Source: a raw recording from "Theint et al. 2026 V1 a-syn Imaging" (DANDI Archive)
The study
Lewy body dementias involve alpha-synuclein aggregates in cortical neurons and impaired visual perception. Thy1-jRGECO1a mice were injected in primary visual cortex (V1) with alpha-synuclein pre-formed fibrils, which seed aggregates, or a control solution, then imaged awake through a cranial window over the following months. The authors ask how this pathology affects spontaneous and visually evoked neuronal activity.

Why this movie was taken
It is one of many recordings in that collection, not chosen for what it shows, and may be uneventful. The mouse is awake and head-fixed before a black screen, with no visual stimulus, 3 months after injection; whether it received fibrils or control is not stated. Two-photon imaging, upper layers of V1. jRGECO1a brightens when neurons and their processes fire; it does not report aggregates. Left: fluorescence. Right: rise above baseline (dF/F against each pixel's 30th percentile in this clip, black 0%, white +60%); faint flickering grain is photon noise. Pixels 1.1 µm; 150 frames, 0.4 s apart (four 10 Hz frames averaged), 0 to 59.6 s, an excerpt of a longer recording. Frames are smoothed and rigidly aligned; motion in depth remains and bleaching is uncorrected. Brief events are blurred by averaging.

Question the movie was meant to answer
What spontaneous activity, if any, occurs in this field without visual stimulation, where and when, and can it be distinguished from noise or movement?

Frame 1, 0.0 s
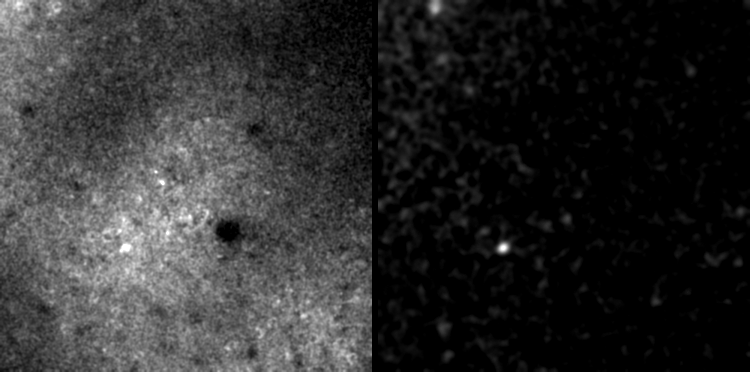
The tissue is upper-layer visual cortex of an awake mouse, a dense felt of dendrites and axons with scattered cell bodies. The Thy1 promoter drives jRGECO1a mainly in excitatory pyramidal neurons, so the diffuse glow is mostly their fine processes, and the few compact bright profiles are probably somata or thick dendrites. Blood vessels carry no indicator: the large round void is probably a penetrating vessel in cross-section, and the broad dim regions may lie beneath surface vessels or express less.

When a neuron spikes, calcium enters through voltage-gated channels, binds the sensor and brightens it within tens of milliseconds. In V1 of Thy1-jRGECO1a mice the signal then halves in only about 110-180 ms, faster than with viral expression (PMC6181368), so a short burst may fill little more than one 0.4 s frame. V1 stays active without a stimulus, through recurrent, thalamic and arousal-related input. The experiment asks whether fibril-seeded synuclein pathology alters that activity, but this animal's treatment is unknown.

At this moment nearly all the network is quiet or below detection. One compact profile, roughly soma-sized and matching the brightest structure in the fluorescence, stands far above its own baseline, with a weaker one at the field's edge. Such confined rises fit calcium transients in individual cells, rather than a population event. A single frame cannot exclude a small shift in depth; a decay or a repeat at the same position would favour firing.

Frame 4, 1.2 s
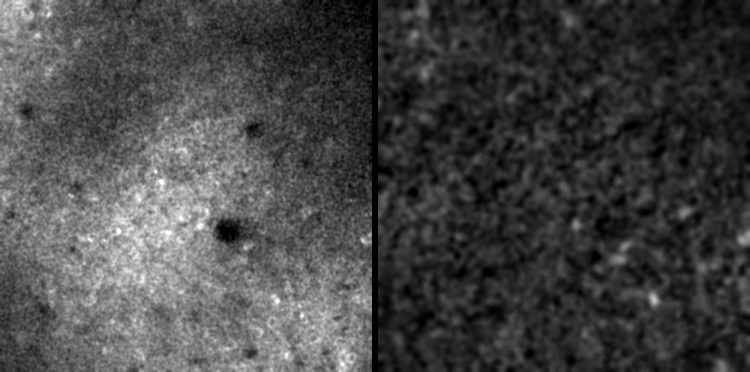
The neuropil now brightens together: after two quiet frames, a modest rise appears within 0.4 s across nearly the whole field, in sparsely labelled areas as well as dense ones. The vessel lumen stays dark, but it holds no indicator and dim pixels are damped, so that says little about the cause. Several compact profiles stand above this rise, clustered around and beyond the vessel and at the field's edge; the clearest lies between the vessel and the lower corner. A shared volley of recurrent, thalamic or arousal-linked input would do this, loading many fine dendrites and axons with a little calcium while a few cells or thick processes fire more strongly. Focus moving in depth could also lift everything at once, but the fine pattern of bright and dark structures matches the quiet frames about as well as usual, so a large shift is unlikely.

The profile that was bright at the start fell from about 37% to 8% above its baseline within one frame and was back to baseline by 0.8 s. With the fast decay of this sensor in Thy1 mice, that fits a short burst of spikes being cleared, although a very brief movement of a small process through the plane would look similar.

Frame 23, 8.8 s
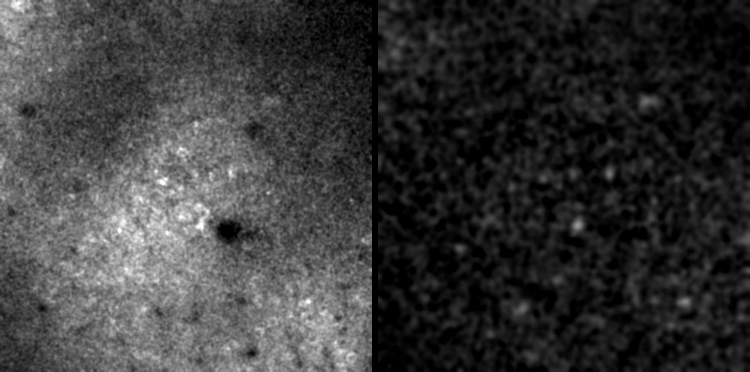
The neurons fire at scattered sites once the shared neuropil rise is over. That rise grew for three frames to a peak at 2.0 s and was gone by 2.4 s, which fits an input volley lasting about a second, since calcium clears fast from this sensor in Thy1 mice. The compact profile seen at 0.0 s fires again at 2.0 s at the same place. At 3.2 s a cell or process in the sparsely labelled tissue beyond the small upper vessel rises about 50% against dark neuropil, fades slightly through 4.0 s and is gone by 4.4 s, a clear calcium transient sustained for three frames.

A ring-shaped profile near the lower corner brightens at 6.4 s; its dim centre suggests a soma whose nucleus excludes the sensor. Its outline stays visible before and after, so firing explains the flash better than entry into the plane. A different, soma-sized profile beyond the vessel climbs at 7.2 s, peaks at 7.6 s and fades through 8.4 s. It sits where a profile was raised at 1.2 s, so one cell has probably fired repeatedly.

Other sites repeat too: one near the lower edge at 4.8 and 7.2-7.6 s, weakly at 3.6 s, and another beside the vessel at 1.2 and 8.8 s. The neuropil lifts again at 4.0 s and from 7.2 to 8.0 s, the latter alongside several of these cells, which suggests shared input.

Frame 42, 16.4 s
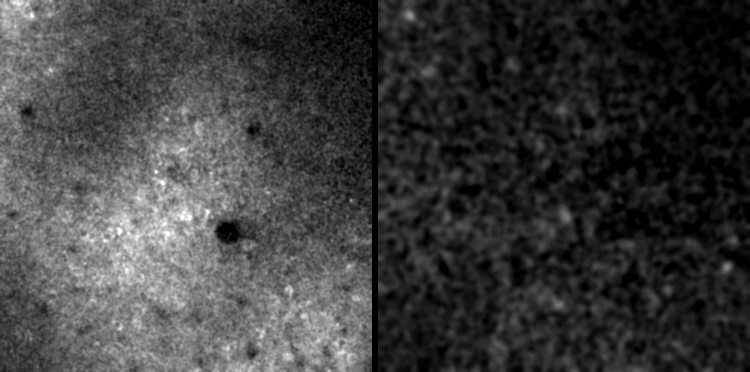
The cortex alternates between quiet stretches and brief firing in scattered cells or processes. At 11.2 s two small profiles about 25 µm apart rise together well above the vessel, probably two cells or parts of one dendrite; one stays raised at 11.6 s and both are dark by 12.0 s.

A cell at the lower edge fires twice: it rises at 12.0 s, peaks at 12.4 s, fades at 12.8 s, and repeats from 14.4 to 15.2 s before falling back. Edge pixels are sensitive to movement, but this rise, fade and repeat at one site fit bursts of spikes. The strongest rise comes at 14.8 s, when a cell or thick process beside the large vessel brightens by about 80%, and profiles at several other sites rise in the same frame. Most are gone by 15.2 s, as expected for short bursts; their coincidence suggests shared input, though a brief movement cannot be ruled out. The profile raised beside the vessel at 14.0 s lies at a different site from the 8.8 s one and is probably a neighbour.

The neuropil lifts at 12.4 s, sinks to its floor at 13.2-13.6 s and is raised again from 14.0 to about 16.0 s, a lift lasting some two seconds. It is stronger in the upper field at 11.2 s and in the lower field at 16.4 s; uneven input or slight tilt could each do this.

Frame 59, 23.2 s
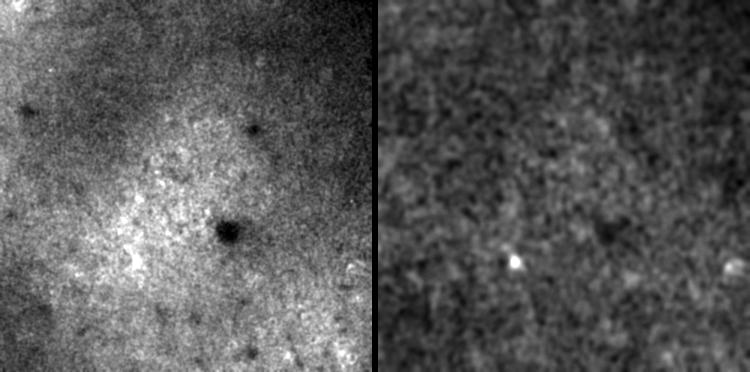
One cell or thick process near the lower edge now gives the movie's most sustained calcium transient. After a smaller rise at 16.8 s it climbs from 18.8 s, stays about 40% above baseline from 19.2 to 20.4 s, fades at 20.8 s and is undetectable by 21.2 s. It holds its site while the neuropil around it falls and rises, so a field-wide brightness change cannot explain it. With a sensor that clears this fast, a two-second plateau probably needs a sustained run of spikes. The same site was active at 4.8, 7.2 and 14.0 s, so this cell fires repeatedly.

Beside a small vessel, another profile gives an equally clean, shorter transient: faint at 17.2 s, about 50% at 17.6 s, 30% at 18.0 s and gone by 18.4-18.8 s, with flat neuropil around it. At 23.2 s a compact profile in the dense neuropil rises strongly where it was raised at 17.6, 19.2 and 22.4 s. A ring-shaped, probably somatic profile also brightens at the field's side.

The neuropil swings quickly, down at 22.0 s, up at 22.4 s, down at 22.8 s and strongly up at 23.2 s. Repeated volleys could do this, yet the fall after 22.4 s is almost complete within one frame, which is at the limit of what calcium clearance allows, so brief movement may add to it.

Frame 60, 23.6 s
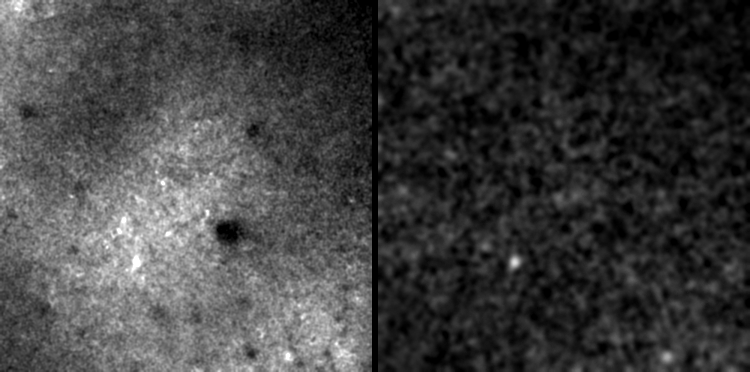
One small cell or thick process in the dense neuropil still holds calcium as the field-wide rise declines. Its signal drops from the top of the scale but stays well above its surroundings at the same site, as expected if a burst of spikes loaded it and pumps and buffers are now clearing the calcium. Two frames cannot establish a full decay, and some of the drop may be the falling background. The cell near the lower edge that fired around 20 s is raised again, though less strongly.

The neuropil loses a little under half of its rise in this 0.4 s step and remains clearly above its earlier floor. In V1 of Thy1-jRGECO1a mice the signal halves in about 110-180 ms (PMC6181368), so a fall of this size fits calcium clearing from many dendrites and axons, with some continuing input to hold the rest up. That makes a shared volley a good explanation for the 23.2 s rise. The ring-shaped profile at the field's side is no longer distinct; a soma that spiked briefly would fade this way, but it is seen in only one frame and may also have slipped from the plane.

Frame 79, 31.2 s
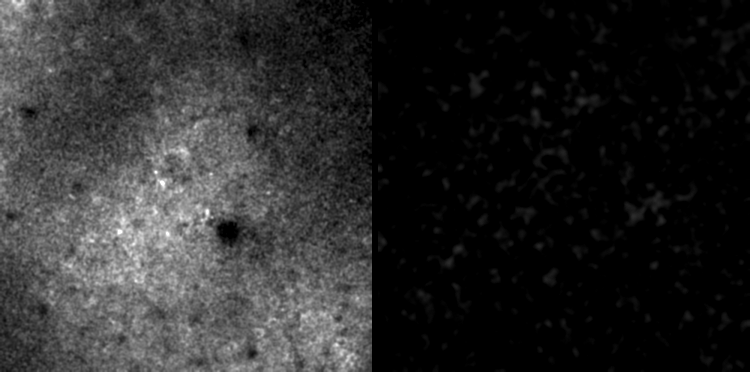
The neurons continue to fire sparsely, with some cells active again at sites used earlier. The small profile in the dense neuropil is back at baseline by 24.8 s, so it fell from its 23.2 s peak within about 1.6 s, which strengthens the case for a calcium transient there.

The cell between the large vessel and the lower corner that fired at 7.6 s is raised again at 28.8 s and at 30.0-30.4 s, against first dark and then bright neuropil, and is gone by 31.2 s. Repeated firing at one fixed site is the simplest reading. At 25.6 s a small cell or process on the lower side of the dense neuropil rises about 45%, keeps about a quarter of that at 26.0 s and is gone. At the field's side, another profile stays raised from 25.2 to 26.0 s.

The ring-shaped soma at the lower corner brightens over 24.4-24.8 s, where it flashed at 6.4 s; its outline can be traced before and after, so it has probably fired, although other rings also look sharper. The neuropil is dim on one side at 26.0 s, at its floor at 26.4 s, raised broadly at 27.2 s and more strongly at 30.4 s, then nearly silent by 31.2 s. The 30.4 s lift takes two frames to build and two to fade, with a pair of compact profiles rising above the vessel, which fits a shared volley.

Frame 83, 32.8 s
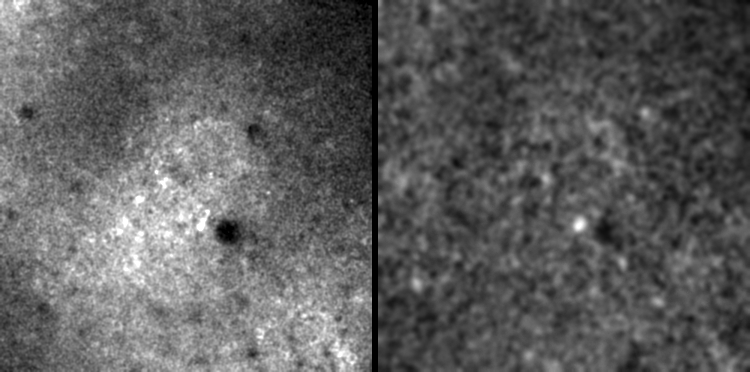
The neuropil goes from a quiet stretch to a field-wide rise in a single 0.4 s step. Until 32.4 s it fades almost to the bottom of the scale, with the upper field fading last and no cell standing out; at 32.8 s it brightens in dense and sparse areas alike, while the vessel lumen stays dark. Cortical networks in quiet wakefulness often alternate between lulls and shared bursts of input, and such a burst could load many dendrites and axons at once. A change of depth is less likely, because the fine pattern of bright and dark structures matches the rest of the clip as well in this frame as in the lull before it, though a small shift cannot be excluded. The dark lumen cannot decide this, since a penetrating vessel is unlabelled at every depth.

A compact cell or process beside the vessel rises far above this background, next to a small bright spot already present. It sits where a weaker rise occurred around 8.8-9.2 s, so a second burst in the same structure is plausible.

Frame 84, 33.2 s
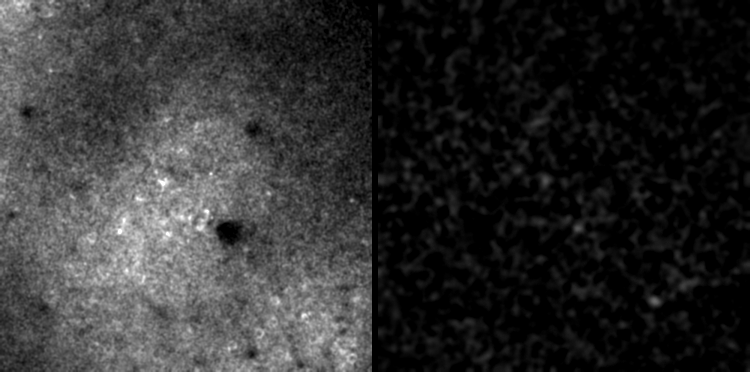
The neuropil loses about three quarters of its rise in one 0.4 s step, so most of the 32.8 s lift lasted about one frame. In Thy1-jRGECO1a mice the signal halves in about 110-180 ms (PMC6181368), so a fall this steep is what brief, shared firing should leave once the volley stops. The large vessel's outline changes no more than between ordinary frames, which gives no support to motion in depth, although a small shift could still contribute.

The profile beside the vessel leaves only a faint residue at nearly the same site. Fast clearance after a short burst accounts for this, so it remains a fair candidate for firing, without a resolved decay.

The cell between the vessel and the lower corner was raised at 32.8 s and still stands about as far above its surroundings now that they have darkened. It is the same site that fired at 7.6 s and again at 28.8-30.4 s. Its independence from the background and its repeats make lingering calcium after modest firing the best reading.

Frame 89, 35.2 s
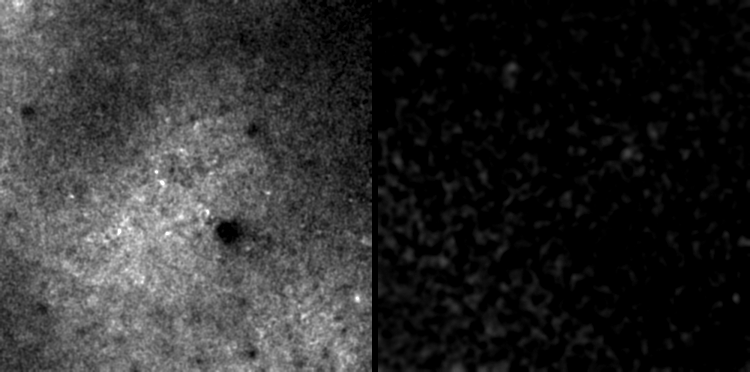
The cortex returns to a near-silent state, with little firing that can be resolved. The neuropil lifts weakly almost everywhere at 33.6 s, falls at 34.0 s, lifts mainly on the sparse side beyond the vessel at 34.4 s, then drops to almost nothing at 34.8 s. Only the opposite, lower side recovers slightly by 35.2 s. These swings are only a few percent. The sensor clears fast enough in these mice to follow changes at this pace, so weak, uneven input could produce them, and slight tilt of the tissue could do the same; the frames do not decide.

The cell between the vessel and the lower corner is no longer distinct at 33.6 s, and the faint residue beside the vessel is also gone, as expected when calcium from modest firing has been cleared.

Near the lower corner, a compact process or small cell stands out in the fluorescence at both 34.8 and 35.2 s, rising about 10-15% above baseline while the neuropil around it is silent. Weak firing over two frames fits, since the field as a whole was not brightening; a process drifting into the plane remains possible.

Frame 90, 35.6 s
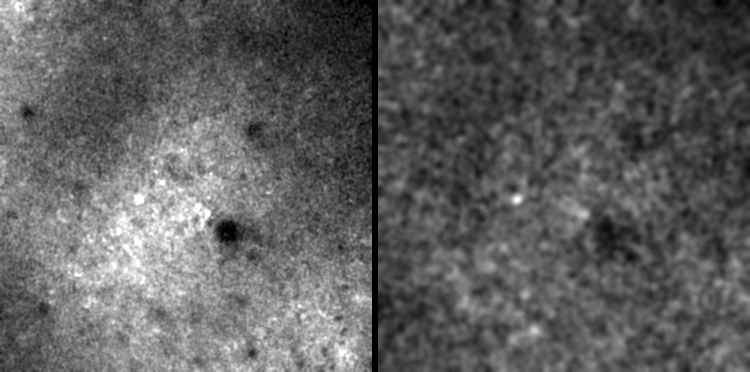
The neuropil jumps from near-silence to a field-wide rise within one 0.4 s step, as it did at 32.8 s, and the large vessel's lumen again stays dark. A shared volley of input after a lull could load many dendrites and axons this way. The vessels keep their usual size and the fine pattern of bright and dark structures matches the quiet frames as well as usual, so a change of depth large enough to raise the whole field is unlikely, although a small one cannot be excluded.

One small cell or thick process in the dense neuropil stands far above this background, where nothing distinct was visible at 35.2 s. A burst of spikes is the likeliest cause; decay at that site would strengthen this. Weaker rises beside the large vessel and toward the lower edge barely exceed the local lift.

The compact profile near the lower corner has lost its distinct brightness as the neuropil rises. Calcium from weak firing would have cleared within this time, so the loss is compatible with firing as well as with a process leaving the plane.

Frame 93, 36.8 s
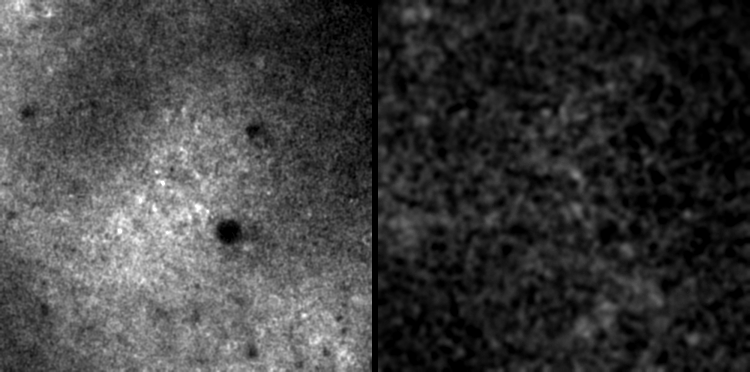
One small cell or thick process in the dense neuropil now gives another good calcium transient, which strengthens the firing reading from 35.6 s. It climbs beyond the top of the scale at 36.0 s while the neuropil around it barely changes, then fades at the same site by 36.4 s and is gone at 36.8 s. A short burst of spikes followed by calcium clearance fits; the speed of the fall is normal for this sensor in Thy1 mice.

A second small profile, toward the lower side of that region, is raised at 36.0 and 36.4 s as the neuropil falls, so it is probably firing too. At the lower corner, a ring-shaped soma that brightened at 6.4 and 24.8 s rises again at 36.0 s, well above the lift around it, and has faded by 36.4 s.

The neuropil stays up for two frames and then declines step by step over about 1.2 s, to reach a low level by 37.2 s. Several cells are active during the same lift. A shared volley is therefore the best explanation, and this is one of its clearest examples, with any depth motion playing a minor part.

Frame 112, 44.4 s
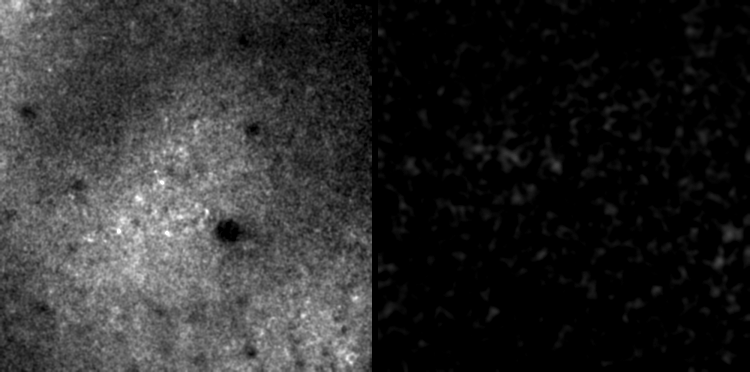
The cortex passes through a shared brightening and back to near-silence twice, while a few cells fire briefly. At 38.4 s several scattered profiles brighten in the same frame, among them the site that was bright at 0.0 s and the one that flashed beside the large vessel at 14.8 s. Shared input could drive them together, though a one-frame coincidence may also involve movement. The neuropil lifts across the field at 39.2 s, stays raised through 40.0 s and declines to near the floor by 40.8 s. A decline over more than a second fits a volley of input to many fine processes better than a momentary change of focus.

At 40.8 s two ring-shaped, probably somatic profiles near the lower corner stand out against dark neuropil, and both have dimmed by 42.0 s. The brighter ring can be traced faintly in the frames before and after, so pyramidal firing is plausible; other rings sharpen too, so focus may help.

The neuropil reaches one of its deepest lulls at 42.8 s, lifts at 44.0 s and is near-silent again at 44.4 s. At 43.2 s one compact profile rises in the dense neuropil and another beside the large vessel, again at the 14.8 s site; neither remains at 44.4 s, when small dark spots, probably capillaries or unlabelled cell bodies, look clearer and suggest a small shift in depth.

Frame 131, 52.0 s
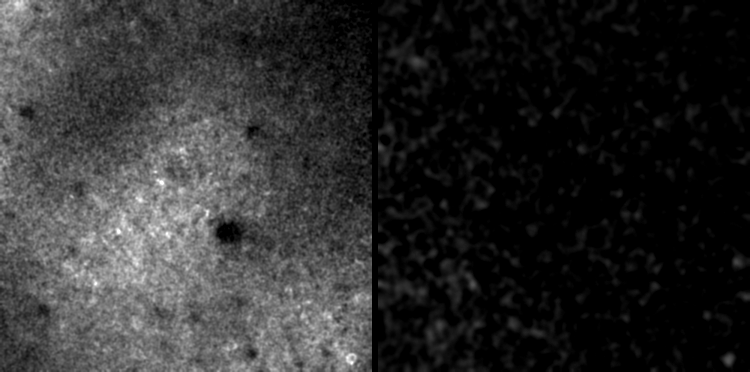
The cortex moves between its quiet floor and one well-resolved shared lift. The neuropil lifts at 44.8 s and weakly at 45.6 s, is almost silent at 46.4-46.8 s, jumps across the field at 47.2 s and then declines in small steps through 48.0 s to near the floor by 48.8 s. A fast rise and a fall spread over about 1.6 s are what a volley of input followed by dwindling firing should produce, and no change of focus is needed to explain them. At 48.0 s two compact profiles at the lower edge stand above the remaining lift and are gone by 49.6 s; cells may have fired there, but edge sites are vulnerable to movement.

After another silent stretch the sparse side beyond the vessel lifts weakly at 50.8 s, and at 51.6 s the neuropil rises everywhere for about one frame, leaving a faint residue at 52.0 s. Uneven input or slight tilt could explain why the weak 50.8 s lift favours one side.

A ring-shaped soma near the lower corner brightens with the 51.6 s lift and still stands about 18% above baseline at 52.0 s, when the neuropil has darkened again. Its outline is recognisable from 50.8 s, so it was already in the plane, and firing followed by clearance is the better explanation. A profile at the field's side rises in the same frame and also outlasts it.

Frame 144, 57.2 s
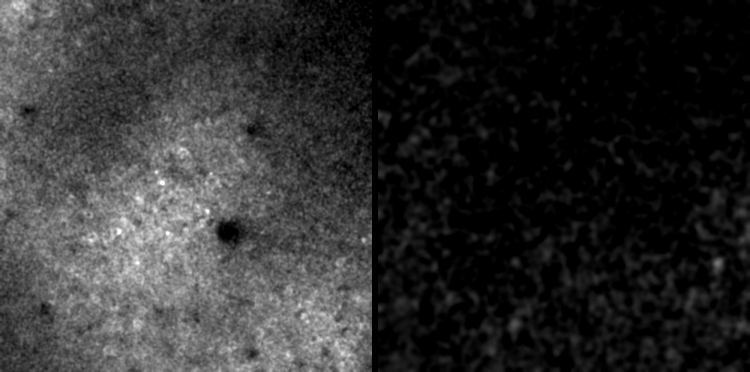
The neurons stay in sparse mode, with single cells or processes brightening briefly at different sites while the neuropil rises and falls separately. The neuropil is at its floor at 52.8 and 53.6 s, yet at 53.6 s one compact profile in the dense neuropil stands out sharply, and it is visible in the fluorescence too. A field-wide lift cannot explain it, so a short burst of spikes is plausible. It is gone by 54.0 s, which this fast sensor allows, but its decay is unresolved. At 54.0 s another profile flashes for one frame in the upper part of the field.

Two more profiles brighten on the lower side of the dense region, one at 55.6 s and a neighbour at 56.4 s. Their sites differ, so these are probably separate small cells or processes, each either firing once or passing through the plane.

The neuropil lifts everywhere at 54.4 s and again, slightly more, at 56.8 s, perhaps from weak volleys; by 57.2 s mainly the lower field remains raised, from uneven clearance or slight tilt. The ring-shaped soma near the lower corner has dimmed by 52.8 s, as it should once the calcium from its 51.6 s brightening has cleared; its faint outline can still be made out afterwards.

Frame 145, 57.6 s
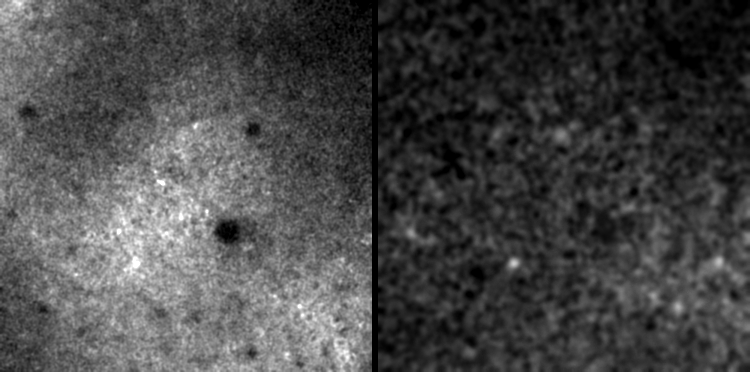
The neuropil again jumps from a low level to a field-wide rise within one 0.4 s step, most strongly between the large vessel and the lower corner, while the vessel's lumen stays dark. A shared volley onto many dendrites and axons could do this, and uneven strength would fit input that favours some processes. Depth motion may add more here than in other lifts, because the fine pattern of bright structures matches the rest of the clip slightly less well than usual; the large vessel nevertheless keeps its size.

One compact cell or process in the dense neuropil rises well above this background, at the site that fired strongly at 23.2 s and was raised again at 40.4 s. Repeated firing of one cell is the simplest reading, although a decay is not yet visible this time. A profile toward the field's side, beyond the vessel, has been raised since 56.8 s, stood out at 57.2 s against dark neuropil and stays raised at the same site, where a similar rise occurred at 25.2-26.0 s. That persistence and repeat make it a good candidate for lingering calcium, though its extra brightness now partly follows the shared lift.

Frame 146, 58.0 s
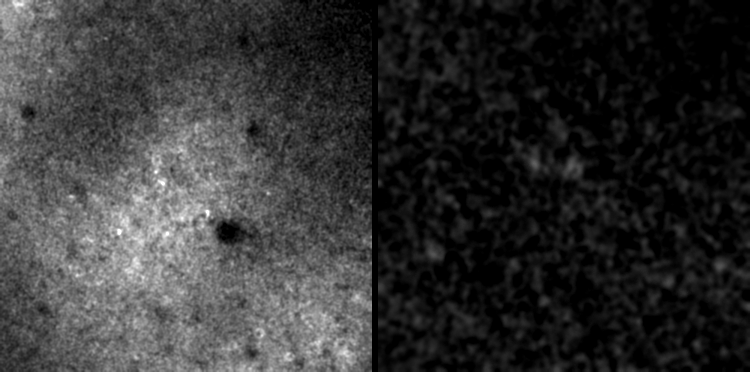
The neuropil loses about four fifths of its rise within one 0.4 s step, so most of the field-wide lift at 57.6 s lasted a single frame, leaving a weak glow. In Thy1-jRGECO1a mice the signal halves in about 110-180 ms (PMC6181368), so brief shared firing can fall this fast; the speed alone does not point to depth motion. A small shift may still contribute, since a ring-shaped, probably somatic profile near the lower corner becomes crisp with only a faint rise above baseline.

The compact profile in the dense neuropil disappears with the lift. That leaves this event without a visible decay, and its case for firing rests mainly on the earlier transients at the same site. The one toward the field's side is much dimmer but still just distinct, now against dark neuropil. Raised for three frames over changing backgrounds and fading in place, it is a reasonable candidate for calcium being cleared after firing.

Two separate profiles above the large vessel stay weakly raised as everything else falls; they may be firing or newly in focus.

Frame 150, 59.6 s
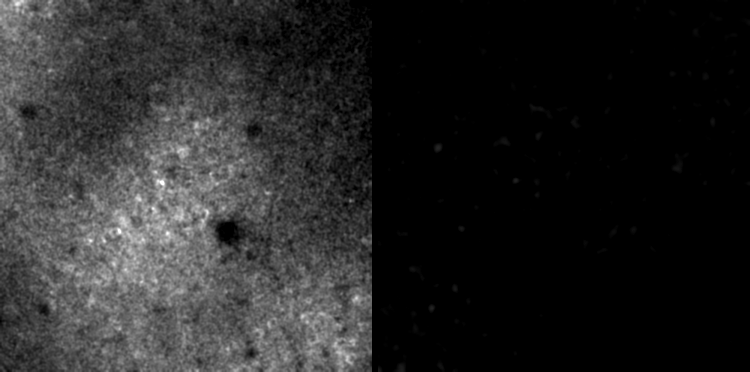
The neurons end the clip in one of its deepest lulls, with no cell showing a convincing burst. The neuropil fades through 58.8 s, lifts very weakly at 59.2 s, then drops to the floor everywhere by 59.6 s. Reduced shared input would do this; uncorrected bleaching probably deepens late lulls, since fluorescence averages about 6% lower in the last ten seconds than in the first. Small dark spots also look clearer beside the large vessel, so a slight shift of the plane is possible.

The two profiles above the vessel are lost by 58.4 s, so neither is a secure firing event. The profile toward the field's side has also faded by then, as calcium clearance would predict. A small profile at the upper edge rises at 59.2 s, at a site that was also raised at 28.4 and 36.4 s.

Overall, sparse firing is best supported by confined rises that fade in place, notably at 3.2, 7.6, 17.6, 18.8-20.8 and 35.6-36.4 s, several at sites that fire more than once. The field-wide lifts behave mostly like brief shared activity in the neuropil, as at 35.6 and 47.2 s, though a part played by movement cannot be excluded.

